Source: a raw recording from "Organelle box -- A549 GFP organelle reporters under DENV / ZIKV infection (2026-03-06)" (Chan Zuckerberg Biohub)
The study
Live A549 human lung adenocarcinoma cells, each well carrying one GFP-tagged organelle marker, were imaged in 3D every 6 hours on a spinning-disk confocal in two uninfected wells, a Dengue-virus well and a Zika-virus well.

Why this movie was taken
It is one of 17 uninfected control fields with this marker (wells A4 and B4; this one is B4), collected for comparison with infected fields. It was not chosen for what it shows and may be uneventful. Left panel: GFP-tagged ATG101, a marker for autophagosome formation sites, as the archive's maximum projection, which may not span the full cell depth; reduced in size, gamma 0.7, fixed contrast, brightest parts can saturate. Right panel: label-free phase reconstructed from brightfield, one plane, same field. 0.353 µm per pixel. There are only 4 frames, at 0, 6, 12 and 18 h after the first, so cells can move, divide or detach unseen between frames. Filming began a few hours after virus was added to the infected wells; no virus was added here. There is no nuclear, membrane or infection channel, and no added correction for bleaching, drift or focus. Fields of one well may overlap and are not independent replicates.

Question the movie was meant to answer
In uninfected cells, how is the ATG101 signal distributed, and do it, the cells' shape or their coverage of the field change over 18 h?

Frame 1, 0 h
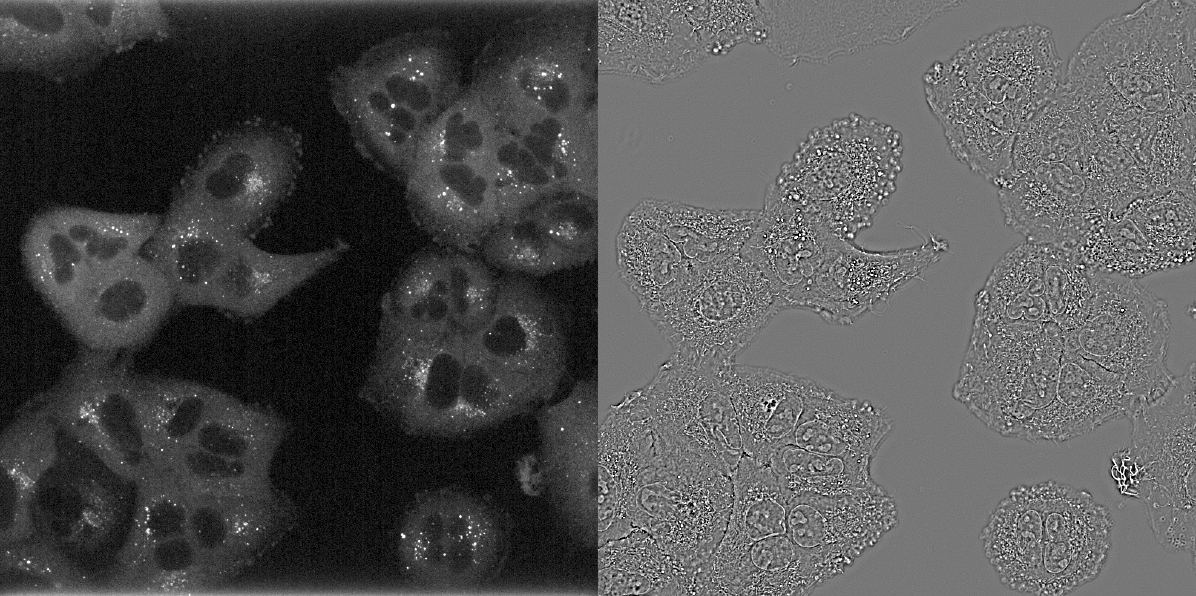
These are A549 lung carcinoma cells, an epithelial line that grows in adherent islands, each cell carrying GFP-tagged ATG101. From other work, ATG101 pairs with ATG13 in the ULK1 complex, alongside FIP200. With nutrients plentiful, mTORC1 restrains that complex and most of it stays cytosolic; when autophagy is triggered, it gathers on ER-associated sites where phagophores form. Such assemblies usually last minutes, so frames 6 h apart sample how many exist rather than follow any one of them. This uninfected field shows the baseline against which virus-driven changes would be judged.

At 0 h the cells hold ATG101 mainly as a diffuse cytoplasmic pool that is much weaker over the nuclei, plus puncta that often cluster beside one face of the nucleus, with a few scattered outward. The puncta are probably a mix of initiation sites and other material, such as protein aggregates or autofluorescent lysosomes; GFP alone cannot separate them or measure autophagic flux. The diffuse level differs modestly between cells.

The cells are spread and attached, leaving open substrate between islands. One cell extends a tapered process into a gap, while its neighbour bears many small rounded protrusions along its edge. An isolated pair of closely apposed nuclei suggests a recent division or a binucleate cell.

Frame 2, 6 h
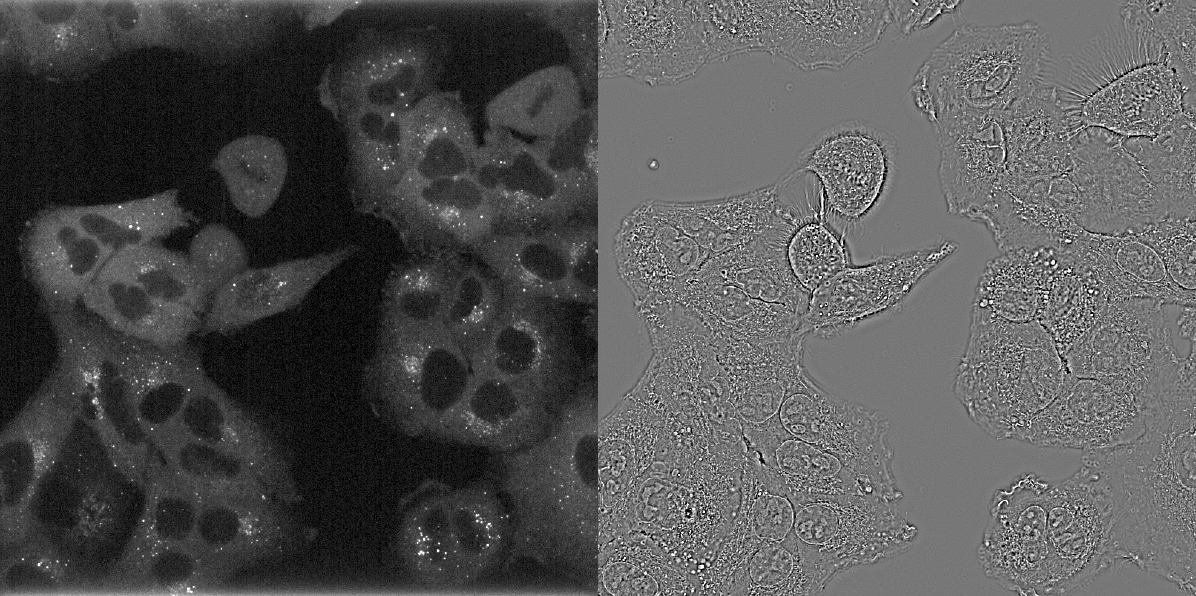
The cells are dividing, so this uninfected field is still proliferating. The isolated cell above the left island and one in the upper right cluster have rounded up, anchored by fine retraction fibres. In each, diffuse ATG101 now fills the cell around a narrow excluded bar, probably the metaphase plate seen edge-on after nuclear envelope breakdown. The isolated one is probably the cell that had the knobbly margin and juxtanuclear cluster at 0 h. A third cell, beside the tapered one, has rounded too, but without a clear plate its stage is uncertain. Another division has probably already finished: the left-island cell that at 0 h had one granular nucleus and no dense ATG101 cluster, perhaps in prophase, is replaced by two nuclei with a cell boundary between them, each with its own small cluster.

The rounded cells have only sparse puncta and no dense cluster. In other cells, CDK1 takes over from mTORC1 and represses autophagosome initiation in mitosis, judged by ATG13 and WIPI2 puncta (PMC7138195). Another group reports that CDK1 phosphorylation of ULK1 and ATG13 promotes mitotic autophagy, although both proteins are diffuse in mitosis there too (PMC7282624). Organelle dispersal or rounding could also thin or hide the puncta.

Interphase cells keep their juxtanuclear puncta, with no field-wide shift. The left islands have broadened their contact, suggesting spreading and migration. In the isolated pair, a boundary runs between the nuclei and each carries its puncta on its outer face, which favours two closely apposed sister cells over one binucleate cell.

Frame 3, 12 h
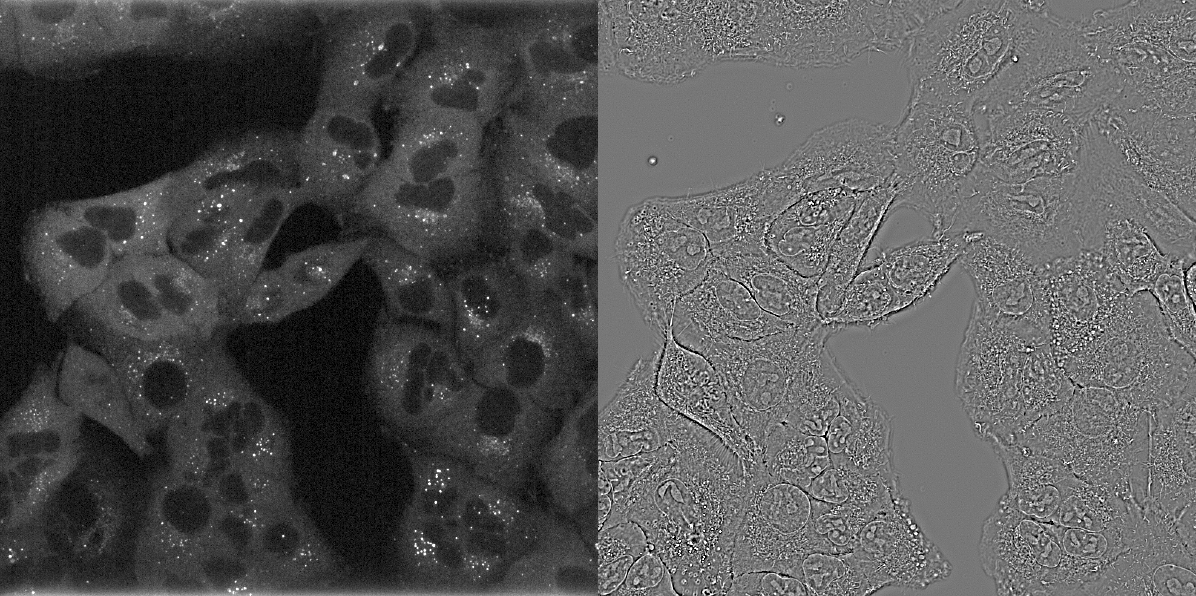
The cells have linked their islands across the open substrate, and coverage has risen from about 77% to 85% of the field. The left group now joins the upper right group, and the tapered cell's tip reaches the right island, enclosing a small gap, while the lower channel stays open. Spreading and migration carry the margins forward, while division supplies more cells.

None of the three rounded cells remains rounded. Flat cells with clear nuclear exclusion occupy their places, consistent with mitotic exit, reformed nuclei and re-adhesion, though the divisions themselves went unseen. The knobbly cell, its neighbour and the tapered cell, three nuclei at 0 h, appear to be replaced by six nuclei, as expected if each divided once. These likely descendants carry ATG101 puncta again, which fits mitotic thinning being temporary, but their identities are inferred.

A further cell, in the lower left island, has probably entered mitosis. It has drawn up between its neighbours on retraction fibres, and diffuse ATG101 fills it around only a small, faint excluded patch. A cell with a dense juxtanuclear cluster lay there at 6 h, and this one has almost no puncta, repeating the earlier mitotic pattern.

The isolated pair has joined the right island, and four nuclei now sit in its place, separated by cell boundaries and mostly with their own puncta clusters. Division of both sister cells would explain this, although neighbours could have moved in.

Elsewhere, ATG101 keeps its diffuse pool and juxtanuclear puncta, with no field-wide shift that would suggest induced autophagy as the cells crowd together.

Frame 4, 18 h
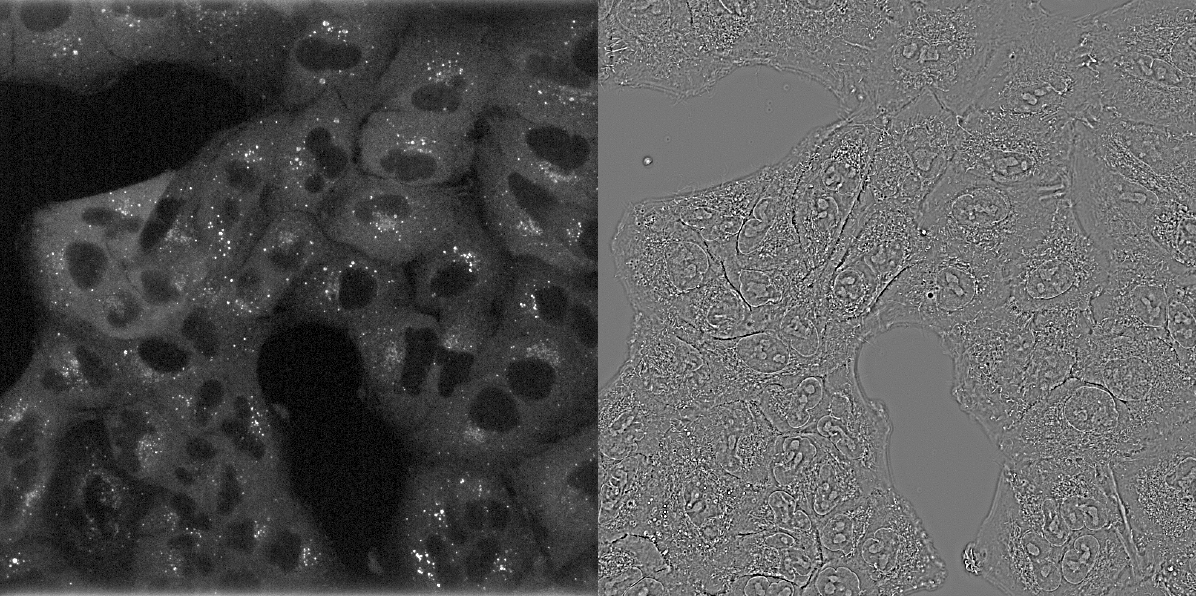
The epithelial islands are fusing into a nearly continuous sheet that covers about 89% of the field. Cells have sealed the small gap beside the tapered cell, whose likely successor is now wedged between neighbours and has lost its free tip, with two nuclei still apparently inside one outline. The probable mitotic cell in the lower left island is no longer drawn up: flat cells with clear nuclear exclusion and dense ATG101 clusters fill the area, consistent with mitotic exit and re-adhesion. The upper gap has shrunk. Cells now bridge the top of the lower channel, moving its end back by roughly 35 µm and leaving a smooth, concave margin there. In other epithelia, concave edges favour purse-string movement and convex ones lamellipodial crawling (PMC12527913); without an actin marker I can't tell which acted here. No cell is clearly rounded in mitosis now.

ATG101 keeps its diffuse pool, nuclear exclusion and juxtanuclear puncta, some within hazy patches. Crowding has therefore brought no obvious autophagy induction, although brief bursts between frames would be missed. Over 18 h the covered area grew by about a quarter, while visible nuclei rose from roughly 35 to 55, an approximate count because many are lobed. Cell number therefore outpaced area and the cells packed more tightly; division probably contributed much of this, with some cells entering from outside the field. ATG101's overall distribution stayed stable apart from the temporary redistribution at mitosis. This is a useful baseline: in infected wells, closer packing alone need not signal a viral effect.

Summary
ATG101 belongs to the ULK1 complex, which other work shows is largely cytosolic when nutrients are plentiful and assembles at phagophore sites when autophagy starts. At 0 h these A549 cells held a diffuse, nucleus-excluded pool plus puncta, often juxtanuclear, in islands separated by open substrate. By 6 h, one left-island cell had probably already divided, and two rounded cells with retraction fibres had a narrow excluded bar, probably a metaphase plate, with diffuse ATG101 throughout and few puncta. A third rounded cell's stage was uncertain. By 12 h, flat cells with clear nuclear exclusion occupied the rounded cells' places, four nuclei had replaced an isolated pair, and a lower-left cell had drawn up with diffuse ATG101 and almost no puncta, probably another mitosis. No division was seen directly. Cells had also linked the islands, enclosing a small gap. By 18 h they had closed that gap, bridged the top of the lower channel and packed into a more continuous sheet. Visible nuclei rose from roughly 35 to 55 while covered area grew by about a quarter, so division was probably a major contributor alongside migration and spreading. Interphase cells kept the same general ATG101 pattern throughout, consistent with basal autophagy, though flux was not measured.

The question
The movie answers this largely. All four frames show diffuse cytoplasmic ATG101, weak nuclear signal and puncta that are often juxtanuclear, with differences between cells. Bright spots stay near 1.5 to 1.8 per 100 µm² of covered area and the typical diffuse level is nearly flat, with no trend over 18 h. The clearest redistribution is in probable mitotic cells at 6 and 12 h. Cell shape does change: rounding at 6 h, flattened cells in those places at 12 h and tighter packing at 18 h. Coverage rises in every interval, about 71, 77, 85 and 89% of the field. Two other uninfected fields, one from each well, fill in similarly (62 to 86% and 69 to 92%) with no large change in spot density. Bursts lasting minutes would be missed, projection or focus could mask small changes, and a few fields cannot represent the whole uninfected population.

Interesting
1. Probable mitotic cells have few ATG101 puncta at 6 and 12 h, whereas likely descendants of the cells rounded at 6 h have many at 12 h. CDK1 may restrain initiation (PMC7138195), although another study finds that it promotes mitotic autophagy (PMC7282624); rounding may also disperse or obscure puncta. Confidence: moderate for the pattern, low for the cause. Test: image every few minutes in full 3D with a DNA dye and FIP200 or WIPI2, with and without CDK1 inhibition.

2. A lower-left cell keeps a weak diffuse pool yet shows puncta throughout, assuming it is the same cell. It may express little tagged ATG101 or be thin there; its puncta could be ATG101 assemblies or autofluorescent lysosomes. Confidence: moderate that the difference persists, low for puncta identity. Test: image untagged cells, then co-label FIP200 and LAMP1 and measure cell thickness.

3. Cells bridging the lower channel at 18 h form a smooth, concave margin. Closure may use a contractile actomyosin cable, lamellipodia or both; concave edges elsewhere favour purse-string movement (PMC12527913). Confidence: high for the shape, low for mechanism. Test: image actin and myosin II during closure, then ablate the edge or inhibit Rac or myosin separately.

